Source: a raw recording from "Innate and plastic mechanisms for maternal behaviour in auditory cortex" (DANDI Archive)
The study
The authors image calcium in excitatory or inhibitory neurons of the auditory cortex of female mice while playing pure tones, recorded pup distress calls, or calls morphed to be faster or slower. They ask how much of the cortex's sensitivity to pup calls is innate, and how experience with pups and oxytocin shape it.

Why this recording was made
It is one of many. NV103 is a pup-naive virgin C57BL/6 female, never co-housed with pups, imaged on three consecutive days as a control for mere exposure to calls under the microscope. This is day 1. Prototypical pup calls (with the most common interval between syllables) were played; the file label appears to list calls 71b, j5b and 61f. Sound times are not stored. One grey panel shows in vivo two-photon imaging of a calcium indicator (type not stated) in excitatory neurons; a cell brightens as calcium rises with firing. The clip lasts 58.11 s (228 frames, about 0.26 s apart), an excerpt from raw frames 462-695 of 1220. Each frame is a running mean of 7 frames (1.8 s), so fast events are blurred in time; 1.3 px smoothing, fixed contrast, no motion or bleaching correction. Fine flickering grain is photon noise. Scale unknown; the picture may be rotated or mirrored. The clip was not chosen for its content and may be uneventful.

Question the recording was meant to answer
Do excitatory neurons in the auditory cortex of a pup-naive female change in brightness while prototypical pup calls are played, and if so, which cells and when?

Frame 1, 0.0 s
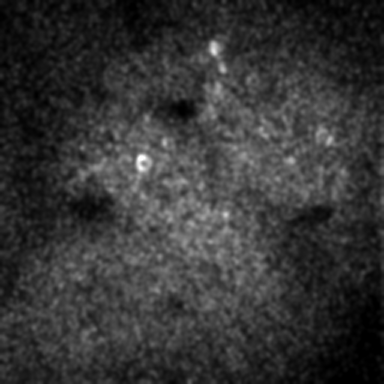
The excitatory neurons of this patch of auditory cortex, mostly pyramidal cells, receive sound-driven input from the thalamus and from one another, while local inhibitory cells, not labelled here, usually hold their firing to sparse, brief bursts. Each spike opens voltage-gated calcium channels; the calcium binds the indicator and the soma brightens, then dims over roughly a second as pumps clear it. The experiment asks whether pup calls drive such transients in a female with no pup experience, which would point to built-in sensitivity.

At this moment the population looks mostly quiet: most somata barely stand out from a diffuse glow, probably the neuropil of fine dendrites and axons. One neuron is far brighter, a ring around a dark nucleus that excludes the indicator, with a faint process, probably a dendrite, leaving it. A compact bright body with a smaller spot beside it, and a few dimmer somata, also stand out. The dark, indicator-free gaps are probably blood vessels or their shadows. A single frame cannot tell whether the ringed cell is firing or simply holds more indicator or resting calcium; its intact nuclear exclusion argues against an overfilled, unhealthy cell. Only a rise and fall would show activity, and without sound times even that could be spontaneous.

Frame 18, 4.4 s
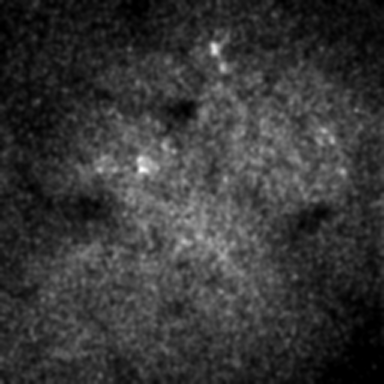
The population shows no clear firing event here; most of what changes is probably the imaging plane cutting the tissue at a slightly different depth. The ringed neuron stays bright while its dark nucleus fills in between about 2.8 and 3.6 s, and its faint process is lost. Calcium entry would brighten the soma without removing its process, so the plane has probably moved from mid-nucleus into the cytoplasm above or below it, perhaps with a neighbour overlapping. The indicator need not have entered the nucleus. The vessel-like gaps also change outline, and an indicator-free vessel cannot do that by firing.

The ringed cell's persistence beyond the roughly one-second decay of a brief burst favours high resting signal, though sustained firing remains possible. A soma on its far side from the small dim neighbour becomes distinct only by 4.4 s. It could be a calcium rise, but arriving with the depth shift, it cannot yet be counted as a response to a call.

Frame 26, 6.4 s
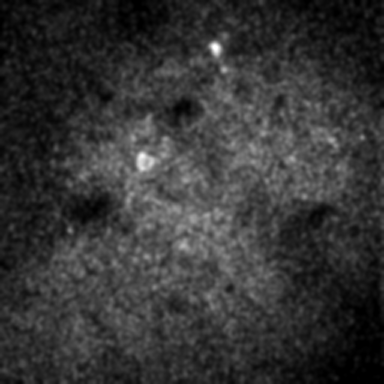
The imaging plane has probably drifted back toward its starting depth, and no single neuron gives a clear sign of firing. The bright neuron regains its dark nucleus, first as a partial ring at about 5.4 s and then as a closed one by 6.1 s, while its rim stays bright. The return of the nucleus supports the earlier reading of a depth shift, and argues against the indicator having leaked into it. The soma on its far side fades over the same second, having appeared with the shift and left with its reversal. That weakens the case for a calcium transient, although the decay of a brief burst could look similar.

The diffuse neuropil does brighten: its glow peaks at 5.1 s, roughly 7% above its level at 3.3 s, and has mostly fallen back by 6.4 s. Shared input to many fine dendrites and axons could do this, but so could a slice through more labelled tissue, and the coincidence with the depth shift leaves the two unseparated. The compact body grows rounder and brighter while its satellite spot dims and its thin extension shrinks to a faint dot. Such opposite changes fit a new slice through one branched structure, but calcium entry into the body cannot be excluded.

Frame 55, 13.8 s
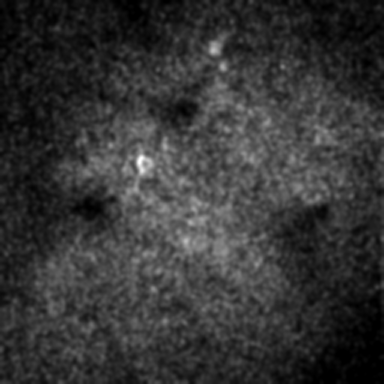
The excitatory neurons still give no clear firing event, and the plane has probably kept shifting slightly in depth. The ringed neuron keeps its bright rim and dark nucleus throughout, and its process, probably a dendrite, returns faintly at 12.5 s and clearly by 13.8 s. Because the process was still missing at 6.4 s, the return to starting depth I inferred then was at best partial. Nearly 14 s of sustained, though fluctuating, brightness strengthens the case for abundant indicator or high resting calcium over a brief burst, though tonic firing is not excluded.

The compact body loses most of its brightness between 6.4 and 10.2 s, while its satellite spot persists and brightens around 10.5 s; an oblique extension then appears beside it from 11.3 s. The fall alone could be calcium clearance, but the opposite change in the satellite and the new extension again favour a different slice. The ringed neuron's neighbour almost vanishes at about 10.5 s, also without any burst to decay from.

Across the patch, a small soma-like ring stands out at about 9-10 s, then fades. The same cell stood out at 0 and 4.4 s, so the plane probably keeps returning to it; a weak transient is possible but cannot be tied to a call.

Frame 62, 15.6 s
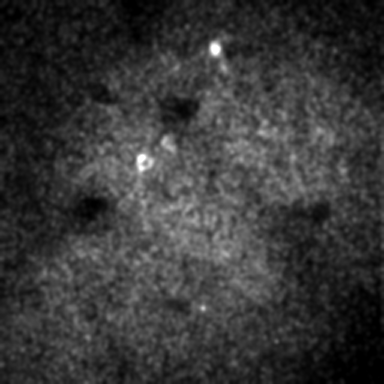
The imaging plane has probably shifted depth again, bringing other parts of the same neurons into view, but this time several signals rise together, so some shared activity is possible. Between about 14.3 and 15.4 s the compact body becomes round and very bright, its oblique extension fades, and its satellite spot stretches into a short strand pointing back toward it. Over the same second the vessel-like gap sharpens and the ringed neuron's process weakens, although its rim and dark nucleus persist. This resembles the combination seen around 5-6 s, as expected if the brain keeps moving between similar depths, perhaps as the animal moves.

The ringed neuron's dim neighbour changes from a thin sliver into a broader, soma-like profile from 14.8 s, with several times its earlier contrast by 15.6 s. Its change in shape suggests that the plane now cuts its cell body. The neuropil also climbs by about 7% from 13.6 to 15.6 s, as it did at 5.1 s. Calcium could therefore be adding to the brightness of the neuropil, this cell and the compact body, but the change of slice comes with all three; a decay while the gap's outline stays fixed would be better evidence of firing.

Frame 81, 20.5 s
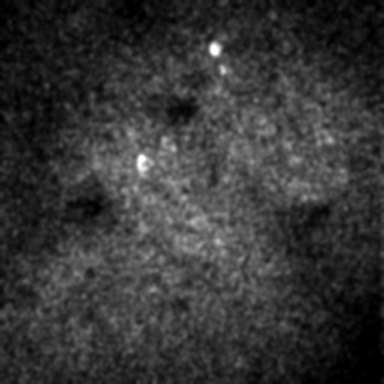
The excitatory neurons again show no firing event separable from tissue movement. The ringed neuron's neighbour holds its brightness until about 16.3 s, then fades and is almost lost by 17.9 s, a time course that could suit calcium clearance, and the neuropil settles from its 15.6 s peak by about 17 s. Over the same period, however, the vessel-like gap shrinks, the ringed neuron's nucleus partly fills in, and a tiny bright point far from both, perhaps a cut process, disappears. Clearance in one cell would not change all of these, so a depth shift is the simpler explanation.

From 18.9 s the nucleus reopens and the gap widens again. The neighbour returns as a dim, broken ring, clearest by 20.5 s, which supports its being a cell body now cut through its nucleus. It stays dimmer than at 15.6 s, so some calcium decay remains possible.

The compact body stays bright for about five seconds, including during the shift. That fits abundant indicator or sustained calcium better than one brief burst; no call response can be assigned.

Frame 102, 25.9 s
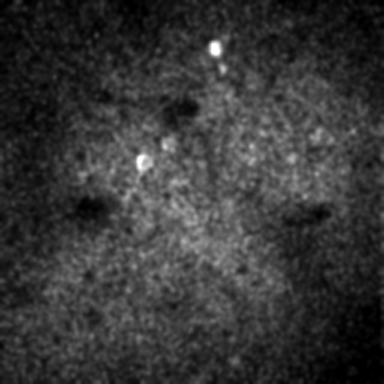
The excitatory neurons still show no separable firing event, and a further drift through depth explains most of the changes. The ringed neuron's nucleus partly fills by about 23.0 s, then reopens from 24.1 s. A thin, curved process appears below its soma as the nucleus reopens and remains, fainter, at 25.9 s; it is probably a dendrite of this cell entering the plane. The compact body dims around 22.3 s and regains its brightness by 25.1 s, a dip and recovery that fit slicing through a body with abundant indicator, though calcium could contribute.

The neighbour is the best candidate for activity: a crescent until about 23.0 s, it becomes a rounder, more filled soma by 25.1 s. A burst could brighten its cytoplasm, but the filled center suggests a cut above or below its nucleus. The neuropil also lifts slightly, by about 4%, to a peak near 25.3 s, roughly ten seconds after the lift at 15.6 s, which itself followed one at 5.1 s. Regularly spaced sounds could produce such a rhythm, but so could repeated movement, and three small lifts are too few to tell. Meanwhile a dark line, probably a vessel branch, briefly extends from the gap at 25.1 s, which again points to tissue movement.

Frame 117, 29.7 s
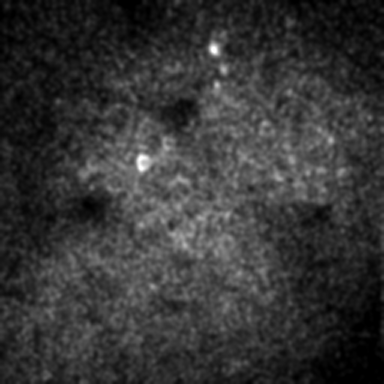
The excitatory neurons still give no separable firing event; the plane has probably drifted through them and partly back. By 27.1-27.6 s the ringed neuron tapers into a thick process and its dark nucleus is largely lost, as expected if the plane grazes the soma where a dendrite emerges. Its nucleus reopens from 28.4 s as that process fades.

The neighbour dims over the same period, then returns as a small ring around a dark center by 29.2-29.7 s. This strengthens its identity as a cell body and weakens the case that its filled profile at 25.1 s was a burst.

The compact body shrinks and dims over about four seconds, so slow calcium clearance remains possible. However, its satellite stretches into a strand and then returns to a spot, while a second spot appears beyond it from 29.2 s. These are probably pieces of one winding neurite crossing the plane. The vessel-like gap widens at the same time, again favouring movement; no call response can be assigned.

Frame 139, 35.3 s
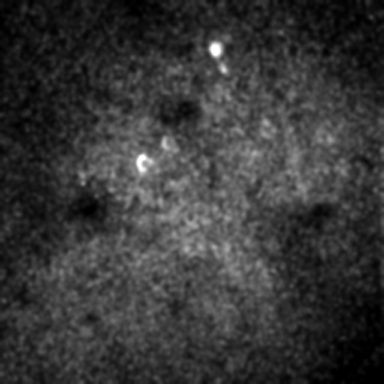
The excitatory neurons go through another drift in depth, again without a separable firing event. The ringed neuron's nucleus partly fills and a process grows out of its soma, thin and curved at 30.7 s, then a straight taper by 32.5 s. This is probably one dendrite sliding through the plane. By 34.3 s the process is gone and the nucleus is open again, and at 35.3 s the rim is broken on one side, a profile not seen so clearly before.

The compact body dims until about 31.5 s, then becomes round and very bright over the next four seconds. That climb is slower than the onset of a single burst, even blurred by averaging, although repeated firing could build up this way. It also accompanies the loss of the dendrite from the plane, as around 15 s, while the vessel-like gap widens until about 33 s and narrows again, so depth explains it at least as well. The neighbour fades and returns as a bright-edged soma on a similar schedule. The neuropil rises only 2-3% at 32-35 s, too little to show a shared response, and none of this can be assigned to a call.

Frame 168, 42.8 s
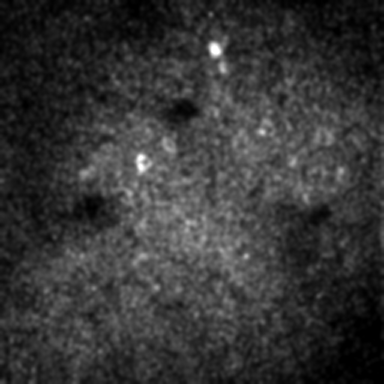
The excitatory neurons complete another depth cycle, and none fires in a way I can separate from it. The ringed neuron shows a thin process below its soma at 36.6 s, loses it as its nucleus fills by 38.9 s, then recloses into a full ring by 42.8 s. The rim broken at 35.3 s was therefore probably an oblique cut through the soma, not damage.

The neighbour looks filled at 36.6 s and fades to a small remnant by 38.9 s, which could pass for a burst and its clearance. It returns by 42.8 s as a thin oval around a dark center, its clearest ring yet, so a changing slice explains it better. The compact body stays bright and regains its oblique extension.

At 42.8 s several small points brighten, one on the edge of a dim soma. Brief calcium rises are possible, but cut neurites or noise are likelier. The neuropil shows no lasting, patch-wide rise, so there is no sign of a strong, shared call-driven input either.

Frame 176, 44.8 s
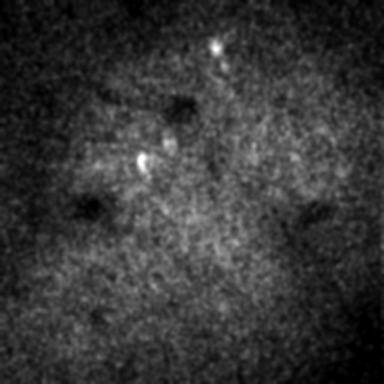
The whole patch of cortex begins to move sideways from about 44.3 s, and by 44.8 s its displacement already exceeds any earlier in the clip, so the animal has probably twitched or shifted. The excitatory neurons show no firing separable from this. The ringed neuron is at its brightest around 43.6 s, loses one side of its rim from about 43.5 s and becomes a crescent tapering into a short process by 44.8 s, as expected if the plane leaves mid-nucleus and grazes the soma near the base of a dendrite.

The neighbour changes from a thin ring to a fainter, broken profile at 43.5 s, then to a filled, brighter soma by 44.8 s. A burst could brighten it this fast, but a dark branch, probably a vessel, emerges from the gap at the same time. The neighbour also looked filled when a dark line left the gap at 25.1 s, so a similar depth could explain both, although the sideways shift means that this cut need not match an earlier one.

The compact body dims while a faint strand appears beyond its satellite. The small points seen at 42.8 s are gone by about 43.5 s, as the slice changes, which favours cut neurites over calcium rises.

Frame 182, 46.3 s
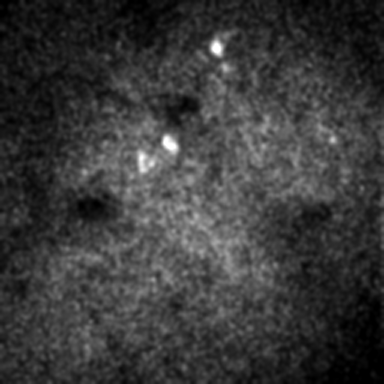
The neighbour of the ringed neuron may now be firing, the best candidate so far for a calcium transient. Its soma brightens steadily from about 45 s and by 46.3 s outshines the ringed neuron, with about twice the contrast of its brightest earlier profile. Because each frame averages 1.8 s, even an abrupt burst would appear as a ramp like this. The activity may not be confined to this cell: the neuropil rises across the whole patch, by about 10% at 46.1 s, its largest rise yet, while the ringed neuron dims, so a general change in illumination cannot explain it.

The tissue is also moving more than at any earlier time. The field slides sideways by about a tenth of a soma's width, peaking at 45.3-46.1 s; the ringed neuron's crescent opens into a V-shaped rim around a dark center, the compact body brightens, and the vessel-like gap spreads toward the neighbour. The shift is half complete by 44.8 s, the neuropil rise by 45.1 s and the neighbour's by about 45.4 s. That order suits a twitch accompanied by neural activity, and in other mice brief twitches, spontaneous or triggered by sounds, are reflected in auditory cortex firing [PMC13326863]. A new depth could still brighten both the neuropil and this cell, and a link to a call remains untestable.

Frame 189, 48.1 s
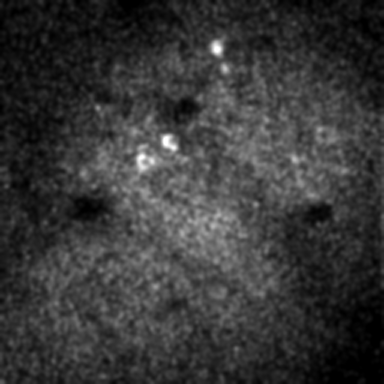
The neighbour of the ringed neuron probably still carries raised calcium, which strengthens the case that it fired. Its soma stays bright for the full 1.8 s while its filled oval develops a notch and becomes a C-shaped rim by 47.6-48.1 s, as expected if the plane moves toward its nucleus. The rim is much brighter than the thin ring at 42.8 s, so a cut through thicker cytoplasm no longer explains the rise as easily, although the two cuts may not match. The cell has dimmed only slightly by 48.1 s, and the averaging prolongs any burst, so one burst and repeated firing look alike here.

The tissue is moving back: the field has undone about half of its sideways shift by 47.0 s, and the patch-wide neuropil rise has halved by 47.5 s. The neuropil follows the movement closely, so its rise may owe more to depth than to shared firing; the neighbour does not follow it, which favours calcium in that cell. The ringed neuron's V closes into a small ring with a faint arc beside it, the vessel-like gap contracts slightly, and the compact body loses its extension. Faint soma-like rings elsewhere are probably other cells cut through their nuclei.

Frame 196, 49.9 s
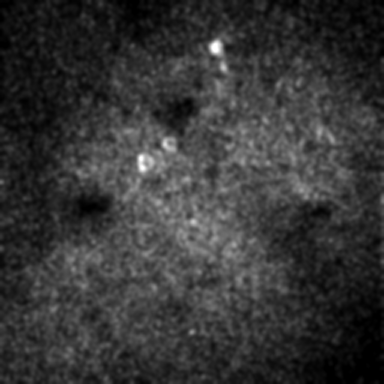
The neighbour of the ringed neuron is probably clearing its calcium, completing the rise and fall expected if it fired. Its soma holds a bright C-shaped rim until about 48.6 s, then dims steadily to a modest ring by 49.9 s, while the ringed neuron stays bright. The nucleus was already in view before the fall, so cutting into it cannot explain all the dimming. The signal stayed above half its rise for just under four seconds, longer than the 1.8 s averaging alone would make a single brief burst, so prolonged or repeated firing is plausible.

The neuropil is back at its earlier level by 48.9 s, when the neighbour still holds well over half of its rise. The neighbour therefore outlasts both the patch-wide brightening and most of the sideways shift, which favours calcium over position alone. The test I set is not cleanly met, however: the vessel-like gap spreads toward this cell as it dims, the ringed neuron closes into a fuller ring with faint strands below, and a dim soma-like ring elsewhere fades. The plane is therefore still shifting, and a thinner rim may add to the fall. This remains a probable transient in one cell, beginning during a movement, with no testable link to a call.

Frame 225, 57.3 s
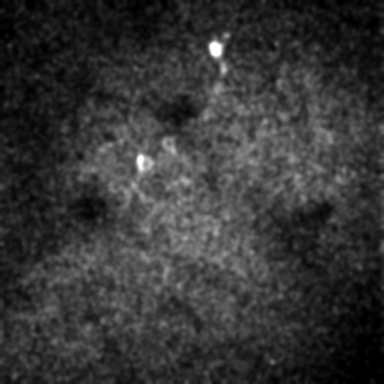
The neighbour of the ringed neuron has probably returned to its resting calcium level, which strengthens the case that it fired around 46-48 s. Its soma is near its earlier brightness by about 51 s, shows a faint partial ring at 52.5 s, becomes a short bar at 53.8 s, and reopens as a dim ring from 54.8 s. Although the plane cuts it in several ways over these seven seconds, it never regains its peak brightness, so depth alone is now a weaker explanation, though the field no longer shifts sideways as it did then and the same cut may not have recurred.

Movement continues on a smaller scale. The ringed neuron's process, probably a dendrite, is clear at 52.5 s and gone by 53.8 s while its soma stays bright. The compact body shrinks until 53.8 s, then swells by 57.3 s to its brightest in the clip, as neurite pieces appear on both sides. The new pieces favour a changing slice, but raised calcium in the body cannot be excluded.

The neuropil stays flat, with no lift near 56 s to continue the roughly ten-second spacing suggested at 5-25 s. The excitatory population thus gives one probable transient in nearly a minute and a patch-wide rise that coincided with movement. That fits sparse firing, but without sound times it neither shows nor excludes a response to pup calls.

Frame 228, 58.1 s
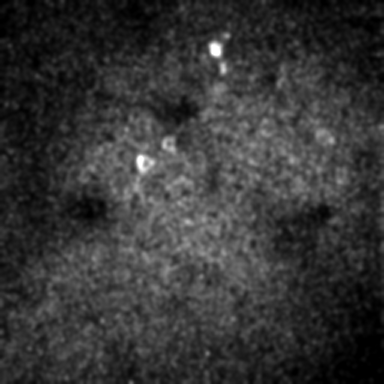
The excitatory population stays quiet as the clip ends, with the plane probably still shifting slightly. The neighbour's dim, closed ring opens into a C-shaped rim by 57.9-58.1 s. It also had a C-shaped rim at 47.6-48.1 s, but then it was much brighter. If the two cuts are comparable, slice shape alone does not explain that brightness, which modestly strengthens the case for a calcium transient.

The ringed neuron's rim thickens into a closed triangle around its nucleus, a profile typical of a pyramidal soma. The forked strand below it, probably dendrite, shortens and blurs, so a new slice explains this better than firing. A dim soma far across the patch becomes more distinct over the last half second; a calcium rise is possible, but the clip ends before any decay could test it. The neuropil shows no shared rise. One probable transient in 58 s, with no sound times, leaves the question of pup-call responses open.

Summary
Excitatory neurons of auditory cortex integrate thalamic and local input. Their spikes let calcium in, the indicator brightens, and pumps then clear the calcium. In awake rats a sound strongly drives fewer than 5% of auditory cortex neurons at any instant [PMC2214813], and this patch also looked mostly quiet for 58 s.

The ringed neuron stayed bright from 0 to 58.1 s. Its nucleus repeatedly filled and reopened and its probable dendrite came and went while vessel-like gaps changed outline, so the tissue was probably drifting through the imaging plane. The compact body's large swings, such as its brightening by 15.6, 35.3 and 57.3 s, came with changes in its branches that suggest drift, though calcium could contribute.

From 44.3 s the whole field slid sideways, further than at any other time, probably as the animal moved. The neuropil then brightened by about 10% across the patch, peaking at 46.1 s, and was back by 48.9 s. The ringed neuron's neighbour gave the one probable transient: its soma climbed from about 45 s, outshone the ringed neuron at 46.3 s, stayed above half its rise until 49.2 s, and was near its earlier level by about 51 s. It outlasted the neuropil rise, which suggests prolonged or repeated firing, although depth shifts overlapped it. Smaller neuropil lifts occurred near 5, 15.6 and 25.3 s, also during drift.

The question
The movie answers this partly. One excitatory neuron, the ringed cell's neighbour, probably changed brightness through firing. It was dim to moderate until about 44 s, very bright at 46.3 s, and dim again by 51 s. Its C-shaped rim was far brighter at 47.6-48.1 s than at 57.9-58.1 s, which argues against slice shape alone, if those cuts are comparable. In two other recordings of this field the same cell also brightens repeatedly, and in one of them some of the rises come without such a sideways shift, which supports its being an active cell. Other bright structures changed mainly as expected from depth drift.

Whether calls drove the event cannot be answered. Sound times are missing, the event began during a movement, and one event cannot be separated from spontaneous or movement-related firing. The neuropil lifts at about ten-second spacing could hint at regular sounds, but the pattern is weak and no lift followed near 56 s. Averaging, noise and drift could also hide weak responses, so the quiet cells are not proven unresponsive.

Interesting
First, the ringed neuron stayed bright for 58 s with its nucleus excluded in suitable cuts. It may hold abundant indicator, have high resting calcium, or fire tonically. I favour the first two, with moderate confidence. A calcium-independent reference fluorophore in the same cell, plus targeted electrical recording, would separate them.

Second, the field's shift was half complete at 44.8 s, the neuropil's rise at 45.1 s and the neighbour's at about 45.4 s, while the ringed neuron dimmed. In other mice brief twitches, spontaneous or triggered by sounds, are reflected in auditory cortex activity [PMC13326863]. A twitch, perhaps startled by a call, could have engaged this cell, or the movement could simply have changed the depth. Confidence is moderate for a transient and low for its cause. Unaveraged, depth-corrected frames aligned to sound times and to video of the face and body, with silent trials, would test it.

Third, the compact body has a satellite and, at 46.3 and 58.1 s, a piece on its other side. It could be a small soma or a swollen neurite, perhaps from a stressed cell. Confidence is low. A z-stack with a structural label and imaging over days would distinguish these.

